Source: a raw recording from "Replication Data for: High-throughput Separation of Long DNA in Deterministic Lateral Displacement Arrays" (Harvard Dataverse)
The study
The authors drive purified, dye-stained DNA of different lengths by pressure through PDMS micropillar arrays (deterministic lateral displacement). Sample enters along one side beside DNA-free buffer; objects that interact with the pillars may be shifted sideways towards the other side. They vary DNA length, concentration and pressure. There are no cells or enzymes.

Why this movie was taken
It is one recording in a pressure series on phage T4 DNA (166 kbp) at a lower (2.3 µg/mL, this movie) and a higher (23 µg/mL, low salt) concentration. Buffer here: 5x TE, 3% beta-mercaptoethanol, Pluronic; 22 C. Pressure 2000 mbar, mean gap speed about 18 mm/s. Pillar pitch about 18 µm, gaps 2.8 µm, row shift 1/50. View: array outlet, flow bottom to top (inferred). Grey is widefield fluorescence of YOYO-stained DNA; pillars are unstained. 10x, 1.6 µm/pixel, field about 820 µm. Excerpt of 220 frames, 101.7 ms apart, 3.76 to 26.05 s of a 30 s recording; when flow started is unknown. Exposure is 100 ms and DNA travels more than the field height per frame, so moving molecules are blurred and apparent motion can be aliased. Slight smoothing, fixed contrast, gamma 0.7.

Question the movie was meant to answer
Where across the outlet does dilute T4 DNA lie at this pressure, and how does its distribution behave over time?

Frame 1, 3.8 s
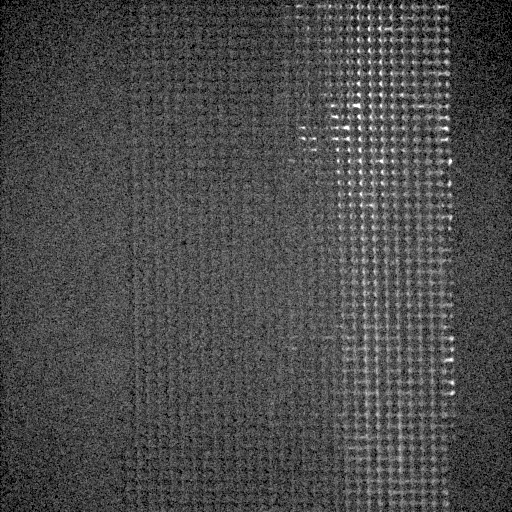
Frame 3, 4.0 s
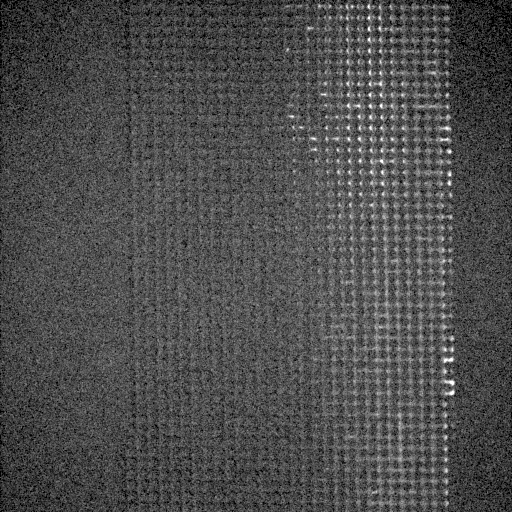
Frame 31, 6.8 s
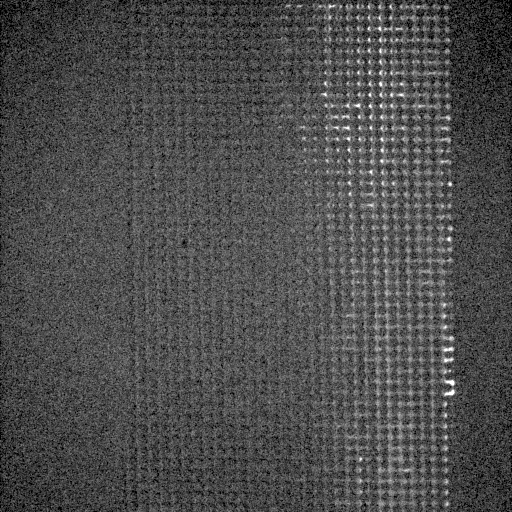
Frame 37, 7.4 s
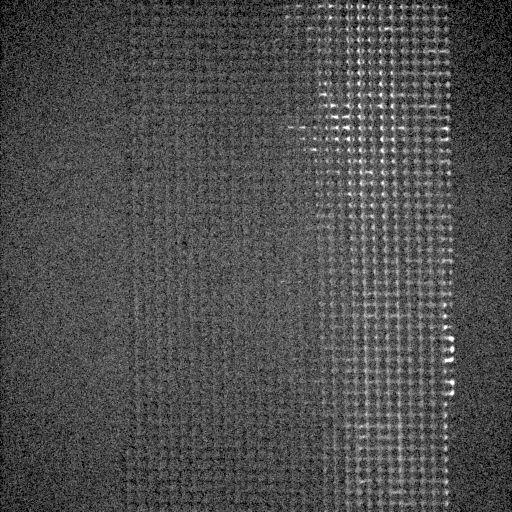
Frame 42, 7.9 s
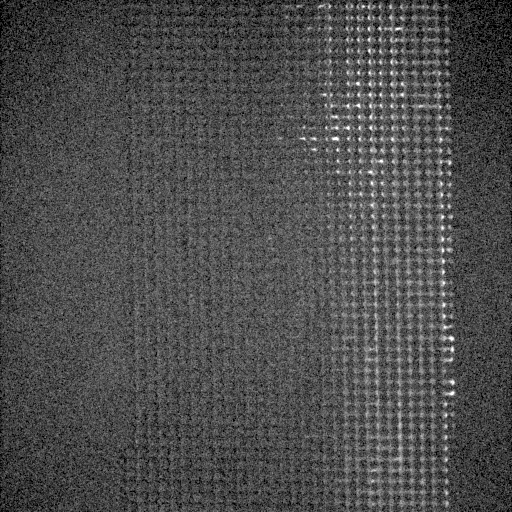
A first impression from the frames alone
Strays and inner-flank bars fall on two parallel oblique lines that keep their place for 22 s. Seen: the bright sites in this zone look ordered. One set lies on the stream's flank and the other about three columns further into the buffer side. In each, successive rows downstream are lit progressively further from the DNA-rich wall, by very roughly one column per one to two rows. Both sets are clear at 3.8, 18.3, 23.4 and 24.1 s, and partly present in many other frames. This slope is far steeper than the 1/50 row shift, so bumping cannot draw it. Known: concentrated DNA in pillar arrays can form collective, oblique structures. Inference: either a fixed oblique defect (scratch, leaning or fouled pillars, mask flaw) creates slow spaces, or DNA is ordered obliquely but pinned at one place even when dilute. The fixed position favours a defect; the doubling with a regular spacing is unexplained. The slopes are eye estimates from contact sheets.

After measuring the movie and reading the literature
DNA flashes recur at fixed, independent pillar spaces
In one movie, long DNA flashes again and again in the same few sheltered spaces between pillars; some of them lie on a slant, but spaces along the slant flicker independently, and a weak link runs only along the flow, from upstream to downstream.

No second dilute recording, bead run or pillar image was available, so why particular spaces light up is untested, and everything below rests on one movie.

Long T4 DNA driven at about 18 mm/s crosses a pillar row in about a millisecond, yet bright bars recur between successive pillars at the stream's inner edge. The first reader saw two parallel oblique lines there and asked whether they mark a defect or ordered DNA.

The bars are real and fixed: the occupancy map of the first half of the movie predicts the second (r = 0.97). One line is confirmed. The outer set moves half a column away from the DNA-rich wall per row downstream (0.49, 95% 0.44-0.53), though its straightness only modestly beats shuffling (p = 0.026, zone chosen post hoc). The inner set is nearly vertical (0.05), and the gap narrows from 4.0 to 2.3 columns. Chains of either lean occur elsewhere.

Timing argues against collective oblique order. Time correlation exceeds 0.2 in 7 of 10 vertical-neighbour pairs of the zone but in 0 of 8 diagonal pairs along the lean; one of seven pairs three or four columns apart reaches 0.26. Four or five outer rows light together in 35 of 220 frames, against about 32 if columns were independent.

The same test showed a delay the first reader did not list. Upstream-then-downstream correlation at one frame exceeds the reverse in 163 of 234 next-row pairs and all 13 column averages of the top stream, and in 108 of 180 pairs in a separate lower region. Buffer and pillar pixels show none, nor do pillar throats. The effect is small (0.067 against 0.016), absent in 71 of 234 pairs, and in the top stream as strong three or four rows away as next door, so DNA need not pass to the very next space. I infer brief holding and release in sheltered spaces; no molecule was followed. The direction supports the inferred bottom-to-top flow.

A local defect or sticky residue remains possible. The matched place is smooth in three concentrated recordings, but their buffer and DNA differ. The 3000 mbar recording has persistent DNA masses with oblique edges leaning the other way.

The source paper describes blobs of long DNA between rows and calls the dilute stream stable; its text does not report these sites. The nearest work read, PMC10893274, found blob shedding coupled only along the flow in sparse arrays of concentrated DNA. What is left as new is a modest dilute, dense-array case.

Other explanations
1. One oblique physical defect (about 20%). For: fixed positions, measured outer slope. Against: the inner set is not parallel; other chains of either lean exist; no visible pillar flaw in bar-off averages, which are coarse (1.6 um/pixel; 41 and 12 frames). Three other movies are smooth at the matched place, but DNA and buffer differ. Not excluded.
2. Collective oblique DNA order or a pinned wave (about 3%). For: concentrated DNA makes oblique waves (PMC10603618, PMC10893274); 1 of 7 pairs three or four columns apart correlates at 0.26. Against: 0 of 8 diagonal pairs exceed 0.2 and joint lighting equals the null.
3. Permanently stuck DNA drawing the lines directly (about 7%). For: two inner sites are almost always lit; the 3000 mbar movie has persistent DNA masses with oblique edges. Against: outer sites switch within 1-2 frames; those edges lean the other way. Residue that makes a space sticky fits the main explanation.
4. Sample-density fluctuation along a lane explaining the vertical link. May contribute: throats also correlate in the same frame (0.08 vs 0.26 for bars in the top stream; 0.10 vs 0.13 in the lower region, so there it could explain much). It does not give the delay, which throats lack in all three regions.
5. Camera smear, lag or shared noise for the delay: pillar and buffer controls show none.

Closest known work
Nearest: PMC10893274 (passages opened). In concentrated lambda DNA (400 ug/mL, C/C* about 4), blobs grow and shed between pillars; in a sparse array shedding cascades downstream with no lateral coupling; a disordered array has steady and fluctuating states at seemingly random places. Same: accumulation between pillars, along-flow coupling, place-to-place differences. Left as new: dilute T4 (C/C* about 0.064), a dense nominally regular array, and a statistical delay without a seen cascade.
PMC10603618 (passages opened): oblique waves and vortex pairs in dense triangular-pillar arrays; collective and moving, unlike this pattern.
PMC9611613 (opened): blobs of long DNA between rows; no fixed-site map in the text.
The group's earlier paper on cyclic DNA patterns was searched for, not found, and not read. Other searches gave nothing closer.

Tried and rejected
Could processing produce it? Frames are consecutive and none repeat. Smoothing of 0.5 px cannot link sites 11 px apart, and analysis used intensities with the nominal gamma undone. Averaging could suggest lines, so simultaneous lighting was tested frame by frame. The 100 ms exposure hides motion within a frame; no molecule was tracked. The excerpt limits the fixed pattern to 22 s.
Rejected or inconclusive: pillar-centroid residuals, biased by bars; bar-off averages, too coarse, one with 12 frames; static-map autocorrelation, where some oblique offsets pass nominally without multiple-test correction; 20 mbar lags, raised at all delays by slow drift; 1000-3000 mbar correlations, dominated by whole-stream undulation and with lateral and diagonal coupling present.
Corrected from my first draft: the rows 2-6 chain (slope +1) leans the same way as the outer line, not the opposite way.

